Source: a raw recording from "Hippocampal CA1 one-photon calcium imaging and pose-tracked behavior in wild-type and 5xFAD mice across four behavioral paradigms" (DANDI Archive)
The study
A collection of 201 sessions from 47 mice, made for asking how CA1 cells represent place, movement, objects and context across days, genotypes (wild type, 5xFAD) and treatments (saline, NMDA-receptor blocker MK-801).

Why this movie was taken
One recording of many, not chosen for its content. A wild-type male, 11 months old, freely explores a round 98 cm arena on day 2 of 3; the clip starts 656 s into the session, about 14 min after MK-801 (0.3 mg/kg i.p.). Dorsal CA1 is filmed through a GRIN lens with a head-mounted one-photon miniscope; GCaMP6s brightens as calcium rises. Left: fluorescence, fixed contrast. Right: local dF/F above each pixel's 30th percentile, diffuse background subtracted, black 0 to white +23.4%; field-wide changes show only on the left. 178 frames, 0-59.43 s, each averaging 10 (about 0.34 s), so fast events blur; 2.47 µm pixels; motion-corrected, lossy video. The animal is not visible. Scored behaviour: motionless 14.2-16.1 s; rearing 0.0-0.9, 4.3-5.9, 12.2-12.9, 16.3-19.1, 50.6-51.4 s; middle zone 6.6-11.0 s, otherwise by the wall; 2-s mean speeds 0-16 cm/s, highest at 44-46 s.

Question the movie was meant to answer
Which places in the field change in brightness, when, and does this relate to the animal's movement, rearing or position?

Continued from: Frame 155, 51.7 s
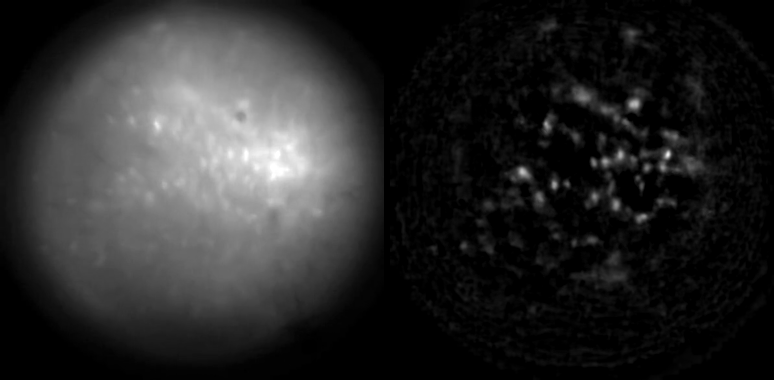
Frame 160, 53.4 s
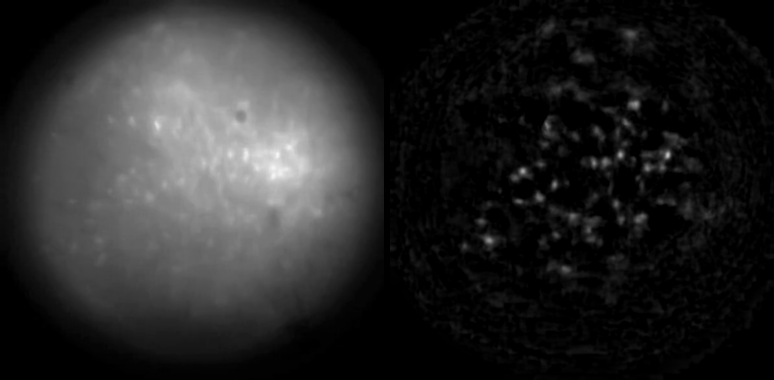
CA1 lets the post-rear group decay instead of building on it, as the mouse slows to about 1 cm/s with no further rear or pause scored. The soma toward the opposite side from the bright cluster peaks at about 52.0 s and then dims. The soma beside the dark spot fades more slowly, and the hazy band near it is nearly gone by 53.4 s. This fits brief firing at the end of the rear followed by calcium clearance, and weakens the likeness to the surge after the long rear, where the neuron at the chain's far end stayed bright.

Replacement is modest and scattered. A small neighbour of the fading opposite-side soma is distinct by 52.7 s, a loose group below the mid-field strengthens through 53.4 s, and two outlying somata stand out only at 53.4 s. One also sharpens in raw fluorescence, suggesting a fresh burst, though small profiles sharpen there together, so focus may contribute. Starting nearly two seconds after the rear, these late cells are unlikely to be driven by landing itself. The mouse also covers little ground here, so head direction, view or internally generated firing are better candidates than a new place.

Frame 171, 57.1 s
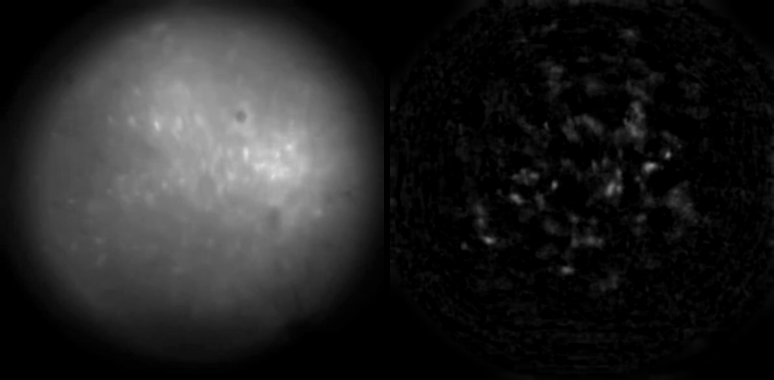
CA1 finishes the two outlying bursts that began about two seconds after the rear, then shifts to a few cells elsewhere as overall activity thins, with no scored rear or pause but almost no travel (1-2 cm/s). Raw fluorescence over the whole field falls about 6% by 57.1 s, in step with this slow spell. The brighter outlying soma keeps climbing to 54.1 s, then decays over the next three seconds; the other fades later. This isolated rise and slow decline strengthens the case for real bursts over the focus sharpening suspected at 53.4 s.

A neuron in the bright cluster strengthens by 54.7 s, is brightest around 55.1 s and wanes as its burst probably tapers. Between it and the mid-field, a close pair emerges at 55.1 s and stays raised from 55.7 s, outlasting the outlying somata. Their separate timing argues against one shared drive; with so little travel, heading, view or internally generated firing seem likelier than a change of place.

Haze also grows around the fixed dark spot from 54.7 s, and profiles soften together by 56.4 s, so out-of-focus cells or neuropil, or a focus shift, could explain that patch and some late dimming.

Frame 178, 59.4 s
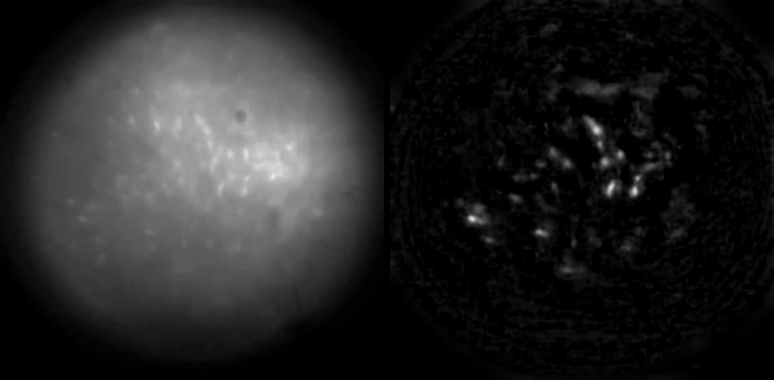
CA1 reverses its late thinning with another staggered recruitment, with no scored rear or pause and the mouse nearly stationary (about 1 cm/s). An elongated profile beside the mid-field, barely visible at 57.1 s, emerges by 57.4 s and is bright by 58.4 s. One neuron of the close pair nearer the cluster climbs with it, while its partner lags. A soma below the mid-field and another far toward the field edge then brighten by 58.4-58.8 s. Smaller cells fill the gap between the two leaders, and a neighbour by the cluster strengthens until 59.4 s.

The elongated profile and the outlying soma also stand out in raw fluorescence, supporting calcium entry from fresh bursts, while the whole-field glow stays near its low. Resolved cells can thus be recruited without running or travel. Profiles sharpen together at 58.8 s and a faint ring forms around the dark spot, so a focus shift may add to the later rises.

Across the clip, concerted recruitment occurs with and without rearing, and no cell group reliably repeats at rears, whereas the diffuse signal rises and falls with speed. Place coding remains untested without tracked position; here heading, view or internally generated firing are likelier.

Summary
Dorsal CA1 neurons, probably mostly pyramidal, fire sparsely. Bursts admit calcium, and GCaMP6s reports it with a fast rise and a decay whose half-time here is about 3 s. Two signals run through the minute. First, raw fluorescence over the whole field swings by about 20%, high when the mouse runs (peaks at 11.4 and 46.3 s) and low when it is still or slow (16, 25 and 57-59 s). Second, resolved cells replace one another. A mid-field neuron fired during the first rear (0.3-1.7 s) and again in the second, when about 15 sites rose within a second (4.4-5.4 s). Other cells took over through the middle-zone crossing (6.6-11.0 s). Activity thinned around the third rear and pause (12-16 s). An abrupt recruitment followed the long rear (19.5-20.5 s), a smaller one came without a rear (30.6-31.6 s), and another group built up at 35-39 s. One neuron clipped the dF/F scale from 31.6 to about 49 s. New groups arose around the last rear (48-51.7 s), and others at 57-59.4 s in a nearly stationary mouse. Strong somatic transients thus persisted after MK-801.

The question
Partly answered. Movement relates to the whole field: mean raw fluorescence follows 2-s speed (r = 0.78, among the best of 30 time shifts, and 0.82 in a region with few cells). The same coupling appears in a second MK-801 mouse (r = 0.75) and in this mouse undrugged in another task (0.57 with body motion), so it is not specific to this drug session. Neuropil and out-of-focus activity, blood flow, focus or light level could carry it [PMC5871355]. It is not strict: it also jumps 9% after the long rear at 3 cm/s. The resolved cells, densest from the mid-field to the bright cluster, follow speed only weakly (r = 0.36). Rearing: recruitment is somewhat denser in rears than elsewhere, mainly through the second, but no group reliably repeats and the third brings thinning. Position: one neuron leaps up at middle-zone entry (6.4-6.7 s), but it also fires by the wall at 31 s, with only one visit and no track. Focus shifts blur some comparisons.

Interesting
1. One neuron looked saturated for about 17 s (31.6-49 s), but pixels on its flank that never clip show at least two bursts (31-32 and 36-37.6 s) and then a slow decline through the fastest run. Repeated firing is fairly certain; a persistent state is not needed. Compare unclipped traces with position and with saline sessions.

2. Close neighbours seemed to exchange activity (9.4-11.4, 31.6-34.6 s), but over all sites correlations are near zero at every separation beyond 20 µm, with no dip between neighbours. Unrelated tuning therefore explains the swaps as well as local inhibition does. Extract demixed sources and repeat the test over whole sessions.

3. About 15 and 14 sites rose within a second at 4.4-5.4 and 19.5-20.5 s, at the edge of what shuffled timing gives (99th percentile 14); the 31 s group is within chance. Shared input around rears is possible, with low confidence. In other mice MK-801 raised CA1 cell-cell correlations [PMC11592077], so test full-rate coactivity against shuffles across many rears and treatments, ideally with field-potential recording.

